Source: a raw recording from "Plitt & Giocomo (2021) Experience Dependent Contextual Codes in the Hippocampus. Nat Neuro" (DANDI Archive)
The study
The authors image hippocampal CA1 in head-fixed mice running virtual linear tracks blended between two extremes (morph 0 and 1), asking how prior experience shapes the representation of position and context. Rare morph mice trained largely on the extremes; frequent morph mice saw all morphs equally often.

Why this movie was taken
It is one of many sessions pairing imaging with behaviour; the excerpt was not chosen for its content and may be uneventful. Awake male frequent morph mouse F1 (CaMKII-cre) expresses GCaMP6f in excitatory neurons (brighter when calcium rises), imaged by two-photon in the pyramidal layer. Left: fluorescence. Right: rise above each pixel's clip median divided by local noise; bright spots are active cells, fine speckle is noise, and steady brightness is removed. Clip 0-44.95 s, 140 frames, about 0.32 s apart, each averaging 5 raw frames, aligned and smoothed over neighbours, so fast events are blurred. Scale not recorded. Laps (morph): 32 (0.5) to 0.7 s; 33 (0.25) 2.8-18.1 s; 34 (0.75) 20.2-38.9 s; 35 (0.75) from 41.1 s. Rewards 10.2 and 33.2 s; lick bouts 10.2-13.9, 23.2-35.4, 43.6-44.2 s. Running nearly stops around 10-12 and 32-34 s.

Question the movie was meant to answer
Which cells become active, when, and does their activity relate to track position, morph, running or reward?

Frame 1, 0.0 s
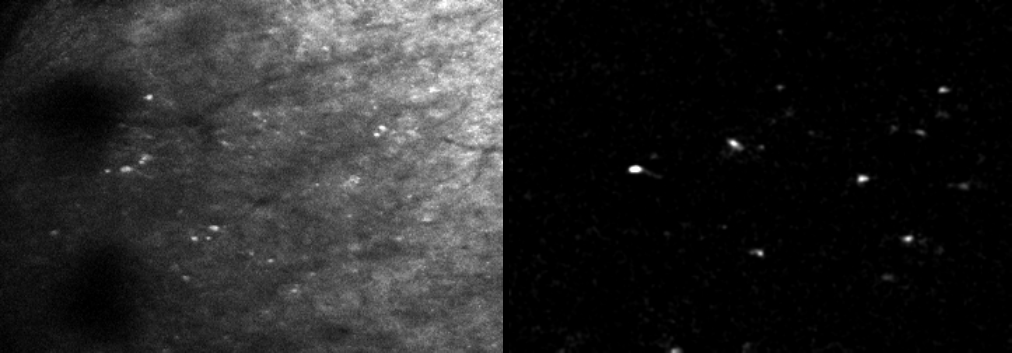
CA1 pyramidal neurons are packed into a thin cell layer. They combine input from CA3 and entorhinal cortex with local inhibition, so that at any moment only a small fraction fire. In other work, many are place cells, which burst as the animal crosses one stretch of a track and can change their firing when the context changes. Each burst lets calcium in through voltage-gated channels, and GCaMP6f reports it with a quick rise and a decay of several hundred milliseconds, so brightness trails spiking. The experiment asks whether such cells follow position, morph, running or reward in a mouse that has met all morphs equally often.

The mouse is finishing lap 32 (morph 0.5), and the network is sparsely active: roughly ten scattered cells rise above their own baseline while most stay quiet. The strongest has a thin tail, probably a dendrite sharing its calcium signal. Active cells lie apart, with silent tissue between them, as expected where neighbours need not share place fields. Some cells bright in raw fluorescence are absent from the activity map, so their brightness is steady, perhaps from high expression. The two large dark areas are probably vessel shadows, where activity could be missed. One frame cannot show whether these cells encode the track's end.

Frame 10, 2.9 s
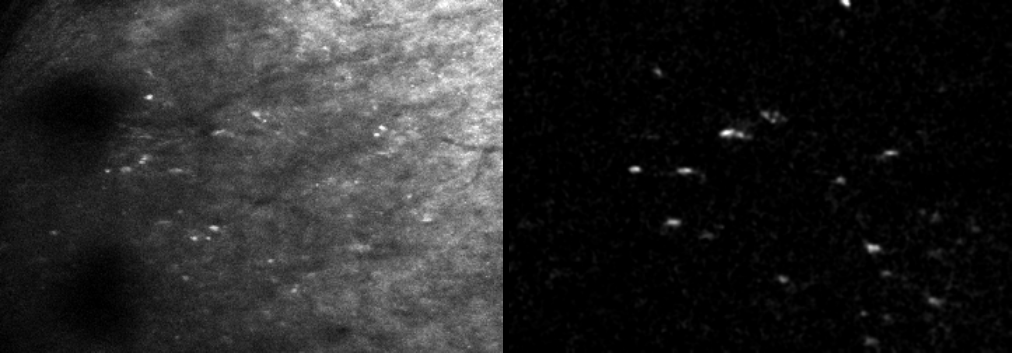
CA1 has handed its activity from one sparse set of cells to another as the mouse passes from the end of lap 32, through the between-lap interval, to the start of lap 33. A strong cell peaks around 0.6-1.0 s and is gone by 1.9 s, as expected when a burst stops and GCaMP6f releases calcium. A cell beside the upper vessel shadow flares with its thin process at about 1.0-1.3 s, then fades. By 1.9 s few cells remain active; by 2.6-2.9 s a different scattered group rises.

The cell with the tail outlasts the others, dimming only late. Several seconds exceeds one GCaMP6f decay, so it probably kept firing across the lap boundary.

The new group could be start-of-track place cells, but some rise by 2.6 s, before the lap begins at 2.8 s. Smoothing may shift onsets slightly, yet between-lap signals or movement could also drive them. Morph 0.25 has barely begun, so no context effect can be read.

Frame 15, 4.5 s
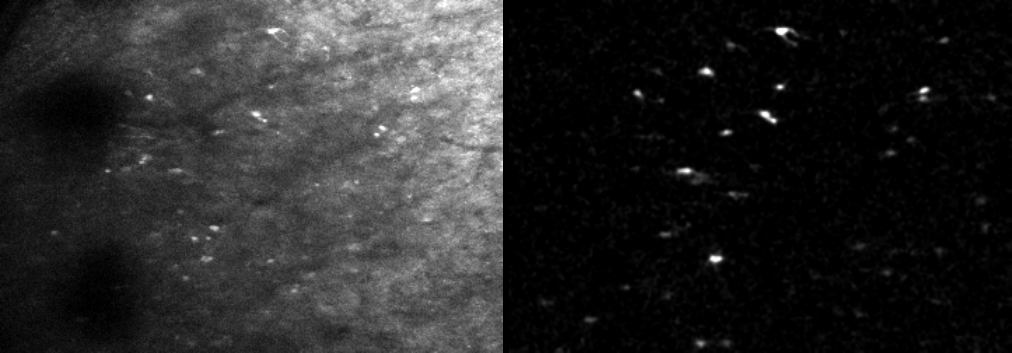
CA1 is passing activity through a sequence of small cell groups as the mouse runs the first 70 cm or so of lap 33 (morph 0.25). The group active at the lap's start peaks at about 3.2-3.6 s. One of its strong cells has nearly gone by 4.2 s, while the central cell holds until about 3.9 s and then dims. A cell with a short process flares only briefly in between, and from 3.9 s a new scattered set builds. By 4.5 s this includes a pair of adjoining bright spots, a cell with a curved process that is probably a dendrite, and a cell near the lower vessel shadow that appears within a single frame.

The staggered onsets argue against one shared surge of arousal or movement. They fit successive place fields, with local inhibition probably keeping each group small. Running speed, steady at about 43 cm/s, is unlikely to order the cells, but at constant speed elapsed time and position cannot be separated. One cell dims and then brightens again by 4.5 s, suggesting a second burst. No reward or licking has occurred on this lap, so neither explains this turnover directly; later laps must test whether the order repeats.

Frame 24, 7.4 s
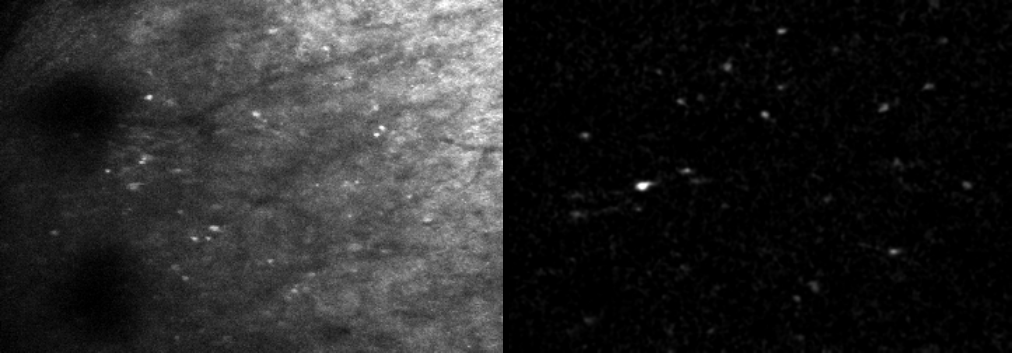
CA1's large early-track group has given way to sparser activity, now led by one cell, as the mouse runs on through lap 33 from about 70 to 200 cm, still before reward or licking. The group stays strong to about 5.2 s and then switches off unevenly: the cell near the lower vessel shadow is almost gone by 5.8 s, while the adjoining pair and the cell with the curved process fade over a second or more. That spread suggests firing stopped at different times, rather than a single inhibitory shutdown.

New cells still join in turn. One far from the vessels flares at 5.2-5.5 s, and two neighbours with thin processes peak near 5.8 s. A cell between the vessel shadows first appears faintly at 5.5 s and builds for about 2 s, which suggests sustained or increasing firing, as on entering a place field. Faint beaded processes nearby are clearest around 6.5 s, but need not belong to it.

The mouse keeps running at 41-43 cm/s, so slowing does not cause the lull; fewer imaged cells probably represent this stretch. If the building cell peaks at the 10.2 s reward, approach to reward becomes a rival to position.

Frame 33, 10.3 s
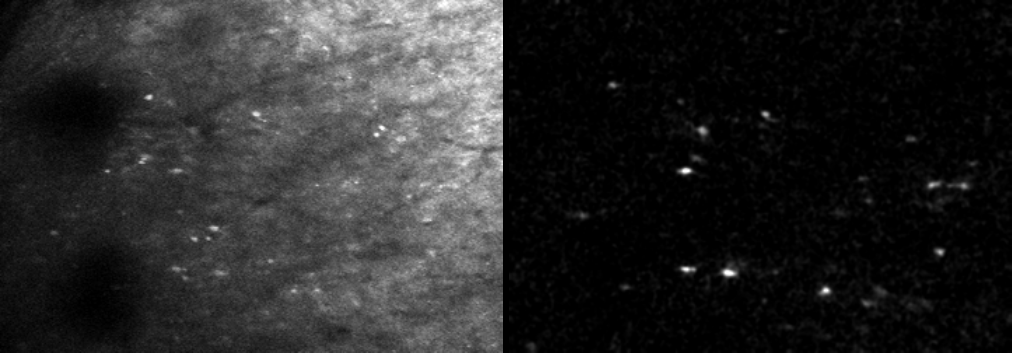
CA1 brings back part of its early-track group as the mouse nears reward on lap 33, then shows a new group as it slows and reward arrives. The leading cell between the vessel shadows stays strong to 7.8 s, dims by 8.4 s and is nearly gone by 9.4 s. It therefore does not peak at reward, which weakens the idea that it signals reward approach and favours a field earlier on the track.

Its neighbour with a short process, quiet at 8.4 s, is the strongest cell by 9.1-9.7 s; the adjoining pair peaks at 9.4-9.7 s and the cell with the curved process returns more weakly. All three also fired together near 4.5-5.5 s, so these cells burst at roughly 70-115 cm and again at 260-290 cm. Two fields per cell, or a signal tied to reward approach, could explain this; a single place field could not.

Between 9.7 and 10.3 s, three strong cells appear together in the tissue beyond the lower vessel shadow. Reward location, reward, licking and stopping nearly coincide here, so none can be singled out. Lap 34's reward will help only if the same cells return.

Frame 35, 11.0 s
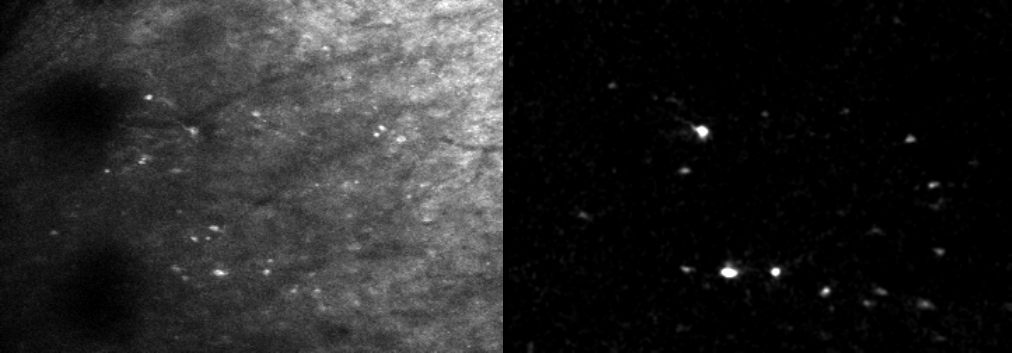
CA1 is narrowing its activity to three strongly firing cells as the mouse nearly stops and licks just after reward. A cell near the upper vessel shadow, faint at 10.3 s, is strong by 10.7 s along with its thin process, probably a dendrite. Of the three cells beyond the lower shadow, the middle one more than doubles by 11.0 s, while another strengthens only to 10.7 s; a neighbour of the middle cell, barely detectable at 10.3 s, is clear by 10.7 s and brighter at 11.0 s. These rises probably reflect continued bursts.

The other two of that trio dim by 11.0 s, as does the cell between the vessel shadows, so the trio was not one unit driven by reward. Their fading may be GCaMP6f decay after firing stopped on approach. Close neighbours change in opposite directions while the tissue stays in register, so a focal shift is an unlikely cause.

A new cell recruited with position almost fixed suggests reward, licking or immobility contributes, though a field at the stopping place remains possible.

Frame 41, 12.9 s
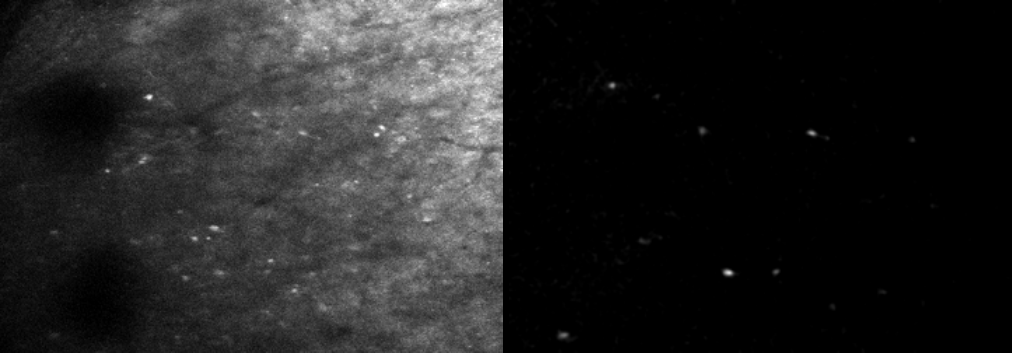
CA1 lets its stopping-place group decline cell by cell while new cells replace it, even though the mouse barely moves until about 12 s. The cell by the upper vessel shadow fades fastest, to well under half by 12.3 s, which fits slow GCaMP6f decay after its burst ended. The two neighbours beyond the lower shadow also decline from about 11.0-11.3 s, but more slowly, keeping roughly half their rise at 12.3 s; one then drops faster than the other. Their slower fall suggests some continued firing.

Two other cells rise before running resumes: one far from the vessels, already active at 10.7 s, peaks again near 12.0 s and is almost gone by 12.9 s; another, with a short process, builds from 11.3 s to about 12.6 s. Such turnover at nearly fixed position suggests that time since reward or a changing internal state contributes. The whole field dims by about 5% near 12.9 s, which may exaggerate the late fading but cannot produce these rises.

The neighbours' decline starts while the mouse is still stationary and licking, so neither immobility nor licking alone sustains them. In other work, CA1 place cells keep encoding location during immobility, some increasing firing when behavioural state shifts [PMC13400744]. Sharp-wave ripples last only about 0.1 s and would not alone produce such long signals.

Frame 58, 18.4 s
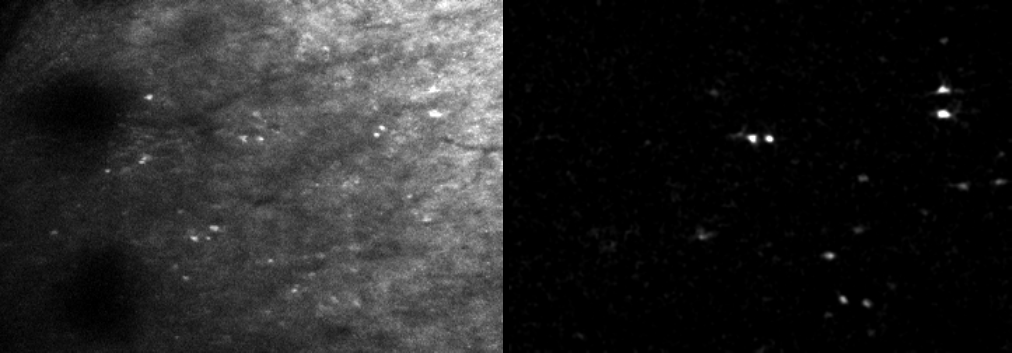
CA1 re-fires part of its stopping-place group as the mouse resumes running on lap 33, falls to a lull, then recruits a larger group around the lap's end. The two strongest cells at 12.9 s fade by 13.9 s. Meanwhile the cell by the upper vessel shadow and two of the trio beyond the lower shadow, all dim while the mouse stood, become strong again at 13.6-14.2 s; one lasts to 14.9 s and the others to about 15.5-16 s. They had burst on arrival near 300 cm and now burst again from about 310 cm onwards. This fits place fields spanning the stop whose firing was suppressed by immobility, whereas the cells that stayed active during the stop do not return.

Licking stops at 13.9 s, yet new cells still follow, including one far from the vessels at 14.9 s and another at 16.5 s, when little else is active. Ongoing licking therefore cannot explain these recruitments; position or time since reward could.

Several cells are strong by 17.5-17.8 s, before the lap ends at 18.1 s, consistent with end-of-track fields. One also led the end of lap 32, which had another morph, so its end-of-track firing repeats. A different cell persists to 18.4 s, when its close neighbour and two distant cells have joined; these latecomers may instead reflect the lap transition.

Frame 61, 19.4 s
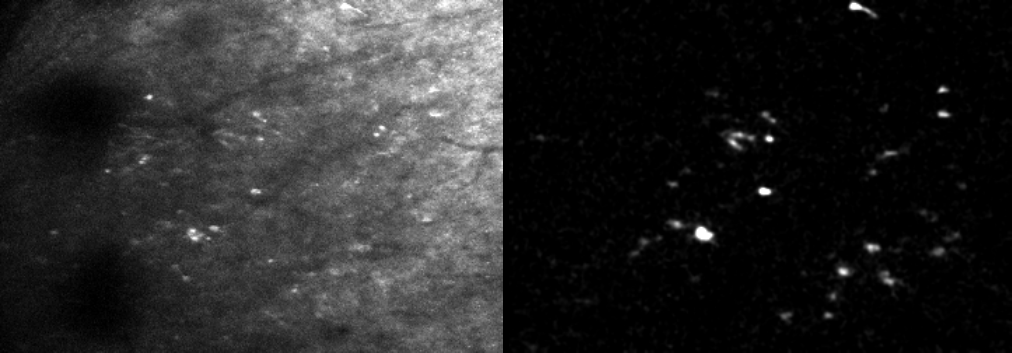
CA1 recruits a new and larger group of cells during the gap between laps, while the lap-end group switches off unevenly. A cell near the lower vessel shadow, faint at 18.4 s, is strong by 18.8 s and among the strongest at 19.1-19.4 s, so it probably fires a sustained burst. A cell with a tapering process and a compact central cell follow, both strong by 19.4 s, as several weaker cells join far from the vessels.

Within the adjoining pair, one cell fades while the other persists. A forked process beside the fading cell brightens meanwhile, so it probably belongs to another cell, perhaps one outside the imaged plane. The two distant cells dim by 19.4 s.

Lap 34 has not begun and no licking is occurring, so these onsets cannot reflect its morph, a new reward or licking. Staggered timing argues against a single arousal surge, and the mouse has been running for several seconds, so running onset is not the trigger; the lap transition or elapsed time could be. Some of this recruitment repeats: three of the weaker sites also peaked at the very start of lap 33, and now do so about a second before lap 34. Such cells may follow the transition itself rather than a place on the new track.

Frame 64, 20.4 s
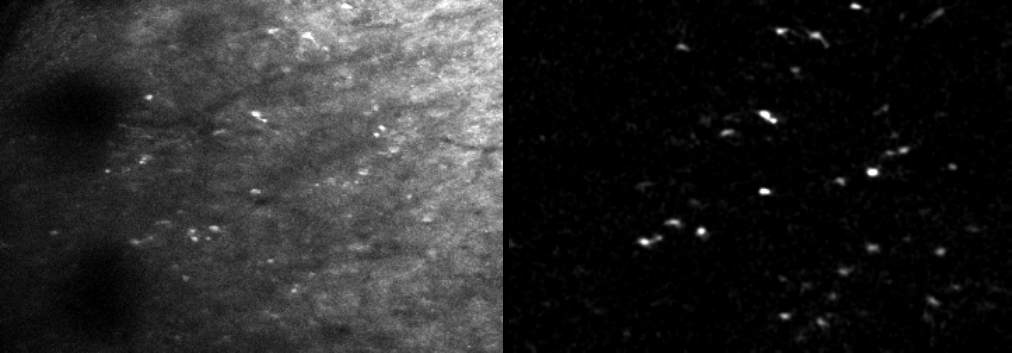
CA1 shifts from its between-lap group towards cells that also opened lap 33, as lap 34 (morph 0.75) starts, again without a sharp break. The strong cell near the lower vessel shadow holds to 19.7 s, then shrinks and dims, as expected when a burst ends and GCaMP6f calcium decays. The cell with the tapering process and two cells far from the vessels also fade, while the compact central cell stays strong past 20.0 s, so it probably kept firing.

Replacements build in parallel: a close-set pair of spots, a cell far from the vessels and another with a short process beside the lower shadow all gain strength by 20.0 s, before the lap begins at 20.2 s. Their onsets therefore cannot reflect morph 0.75. Two further cells, faint at 20.0 s, are clear by 20.4 s and fit lap-start firing better, though smoothing blurs that timing.

Several of these sites are not new. The close-set pair is the adjoining pair from early lap 33, one of the two later cells is lap 33's cell with the curved process, and the spot peaking near 20.0 s beside the fading forked process is the central cell that led lap 33's start. Cells thus recur at lap starts across two morphs, some slightly earlier this time.

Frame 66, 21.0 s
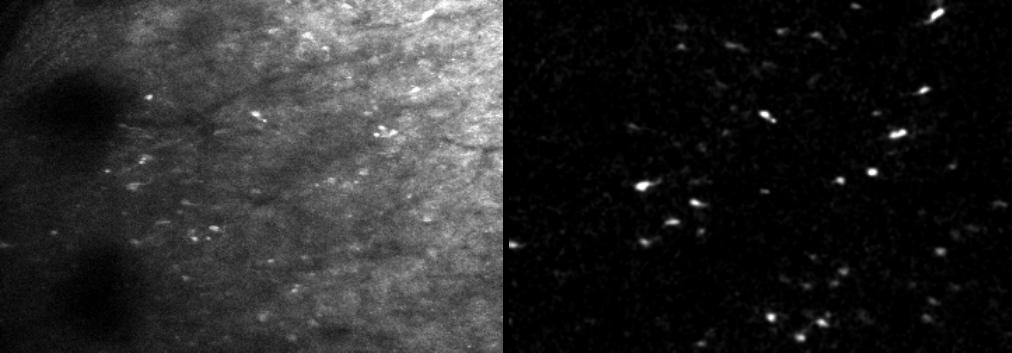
CA1 now adds a group of cells whose main rise follows the start of lap 34, and several of them also fired early on lap 33, making them good candidates for early-track place cells shared by morphs 0.25 and 0.75. A cell between the vessel shadows and its neighbour, each with a thin process, are faint at 20.4 s, clear by 20.7 s and stronger at 21.0 s. Far from the vessels, an elongated site flares by 20.7 s, and two other cells become strong by 21.0 s. The continued growth suggests ongoing bursts as the mouse enters this stretch.

An elongated cell nearer the lower shadow and a small cell farther off peak at 20.7 s, as they did within a second of lap 33's start. The cell between the shadows behaves differently: it led lap 33 at about 190-220 cm and now fires at 20-70 cm, so its field, if it has one, moved between these two laps.

A compact central cell strong at 20.4 s is almost gone by 21.0 s, and a round cell below the newly active neighbours also fades, fitting GCaMP6f decay. The close-set pair only begins to dim. Reward and licking are absent, but elapsed time since the lap began still competes with position.

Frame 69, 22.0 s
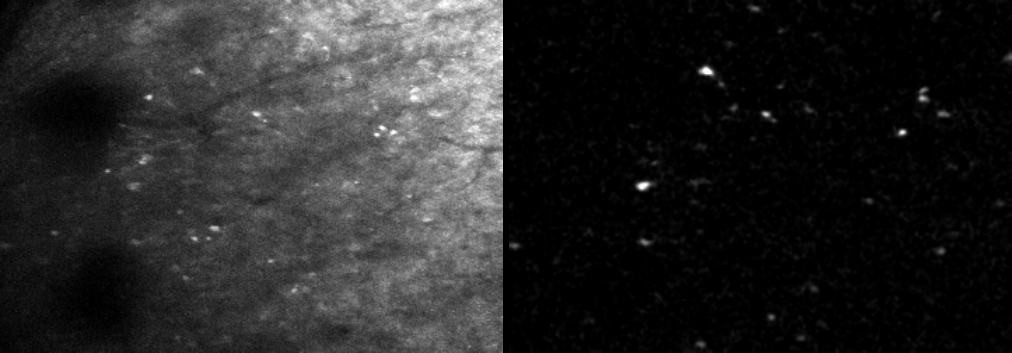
CA1 thins from its early-track group to a few strong cells as the mouse runs on through lap 34. Of the two neighbours recruited just after the lap began, the cell between the vessel shadows stays strong to 22.0 s and so probably keeps firing, while the other dims by 21.3 s and is almost gone by 21.7 s. Most cells beyond the lower shadow fade over the same second, consistent with GCaMP6f decay after brief bursts.

One cell to the side of the upper shadow takes over, faint at 21.3 s and among the strongest by 22.0 s, as on entering a place field. It was also strong at 4.5 s on lap 33; both times the mouse was near 70 cm, so this cell repeats its place in two morphs. A small spot beside it appears at the same time but dims as the cell brightens, so it is probably another cell's body or process.

Lap 33's early group lasted to roughly 115 cm, whereas this one has thinned by about 70 cm. The mouse is slower here (about 34 against 43 cm/s), which would prolong activity rather than shorten it, so morph or lap-to-lap variability is the likelier cause. There is still no reward or licking.

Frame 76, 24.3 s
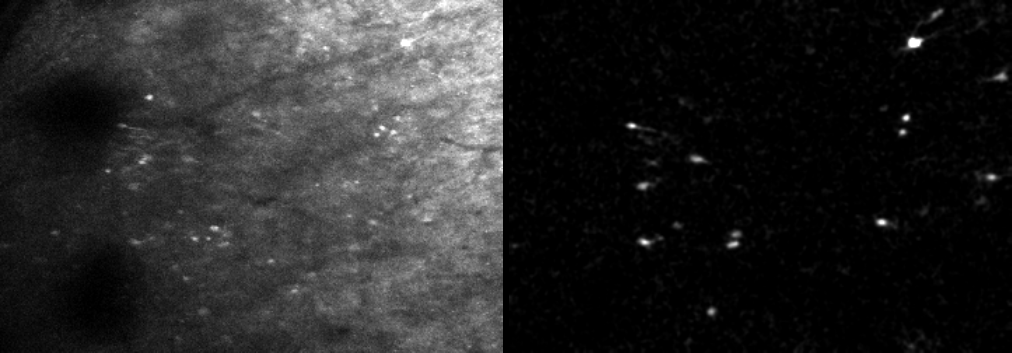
CA1 passes through a brief lull and then recruits a larger group far from the vessels, around the time the mouse begins licking at 23.2 s. The cell beside the upper shadow holds to about 22.6 s and is gone by 23.3 s, while an elongated site and beaded processes near that shadow brighten. One process stays bright to 24.3 s, suggesting continued firing.

The strongest newcomer is faint at 23.6 s and intense by 23.9 s, when a branching process beside it, probably its dendrite, also lights up. This speed fits a strong burst. Two spots below it also rise; the lower one had faded after 22.0 s, so it probably fires again, as does the cell between the vessel shadows.

Reward is still nine seconds away, so its delivery cannot drive this group. Licking or reward expectation could, but two members are already faintly active at 23.3 s, close to lick onset, and place fields fit equally well. If these cells fade while licking continues, licking alone becomes less likely.

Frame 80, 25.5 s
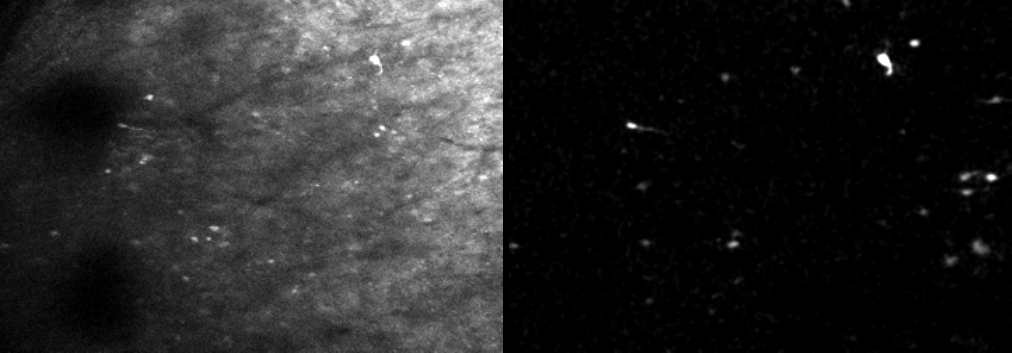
CA1 drops most of its lick-onset group within about a second while licking continues, so licking alone does not sustain these cells; position or elapsed time remains possible. The two spots below the strong distant cell are weak by 24.9 s. That cell's branching process is gone by then, while its body only shrinks and dims. The process signal was weaker to begin with and the body is at the top of the display range, so this contrast alone cannot show that calcium clears faster from the dendrite.

A neighbour with a hooked process, probably a proximal dendrite, is faint at 24.9 s and intense by 25.2 s, when it also stands out in raw fluorescence. It is still strong at 25.5 s, so it probably fires a powerful burst, as on entering a place field. It was silent on this stretch of lap 33, so morph or lap-to-lap change could matter. A small cluster farther out builds more gradually.

An adjoining pair between the vessels and these cells peaks at 24.6-24.9 s, then fades, while the process beside the upper shadow stays bright, suggesting prolonged firing. Reward is still nearly eight seconds away.

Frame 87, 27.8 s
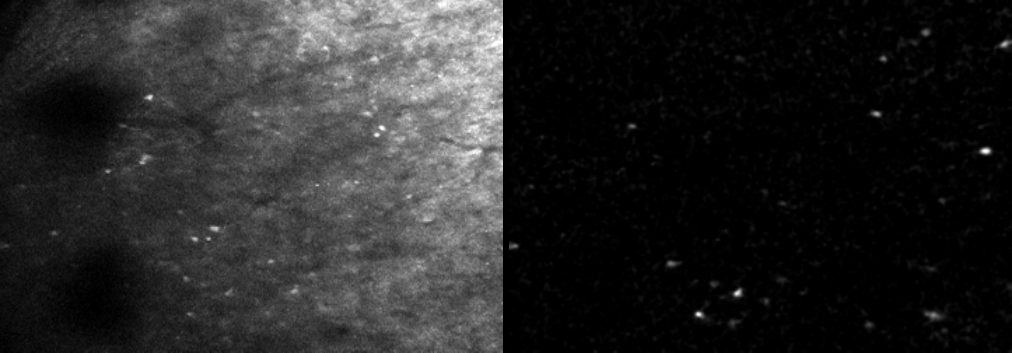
CA1 replaces its mid-lap group with fewer, mostly weaker active cells, so turnover continues while the mouse keeps licking and reward is still over five seconds away. The mouse has slowed to about 21 cm/s since 26 s, so it crosses fewer fields each second, which may thin activity. The cell with the hooked process stays intense to 25.9 s, then loses its hook by about 26.5 s, while its soma fades only from about 27 s. Saturation of the soma again prevents a fair comparison of clearance in the two compartments. The cluster farther out fades by about 26.5 s, and the long-active process beside the upper shadow is faint by 27.2 s, so its prolonged firing has probably ended.

A cell beside that cluster takes over, faint at 26.2 s, strong with a short process by 26.5 s and still strong at 27.8 s, which suggests repeated bursts. Beyond the lower shadow, one cell is active by 27.2 s and a neighbour joins only at 27.8 s. Successive place fields fit this staggered order, but elapsed time or growing reward expectation remains possible.

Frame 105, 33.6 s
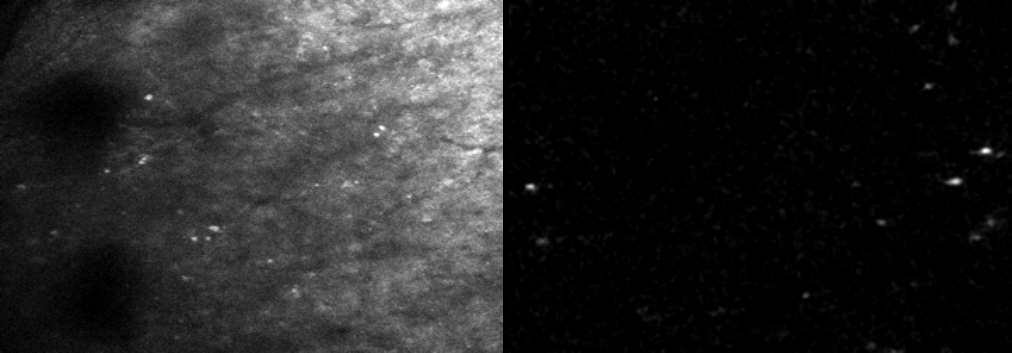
CA1 narrows to one sustained cell on the approach to reward, then rapidly changes its active group as the mouse nearly stops. Most cells fade by 29.8 s, when a cell between the vessel shadows dominates with its thin process, probably a dendrite. It strengthens to about 30.7 s and is still visible at 33.6 s, so it probably fired repeatedly. Its process drops to about a quarter of its own peak by 31.4 s while the soma keeps about 70%, which fits faster calcium clearance in thin dendrites or weaker dendritic invasion by later spikes. A long process below it strengthens towards 32.7 s. This is not the cell that led before lap 33's reward, which lies well away and is silent here.

Two distant cells are strong by 31.7 s; others join by 32.7 s, before reward at 33.2 s, so reward delivery cannot trigger them. One of the first two belongs to lap 33's stopping-time trio. It fires here at about 305-325 cm while the mouse is still running, and on lap 33 fired at 300 cm and again from 310 cm, so position explains it better than reward or stopping.

Most are faint or gone by 33.6 s, when two other cells shine. One occupies the spot strong at 27.8 s, so it probably refired and is not reward-specific. The remaining strong cells of lap 33's stop stay silent.

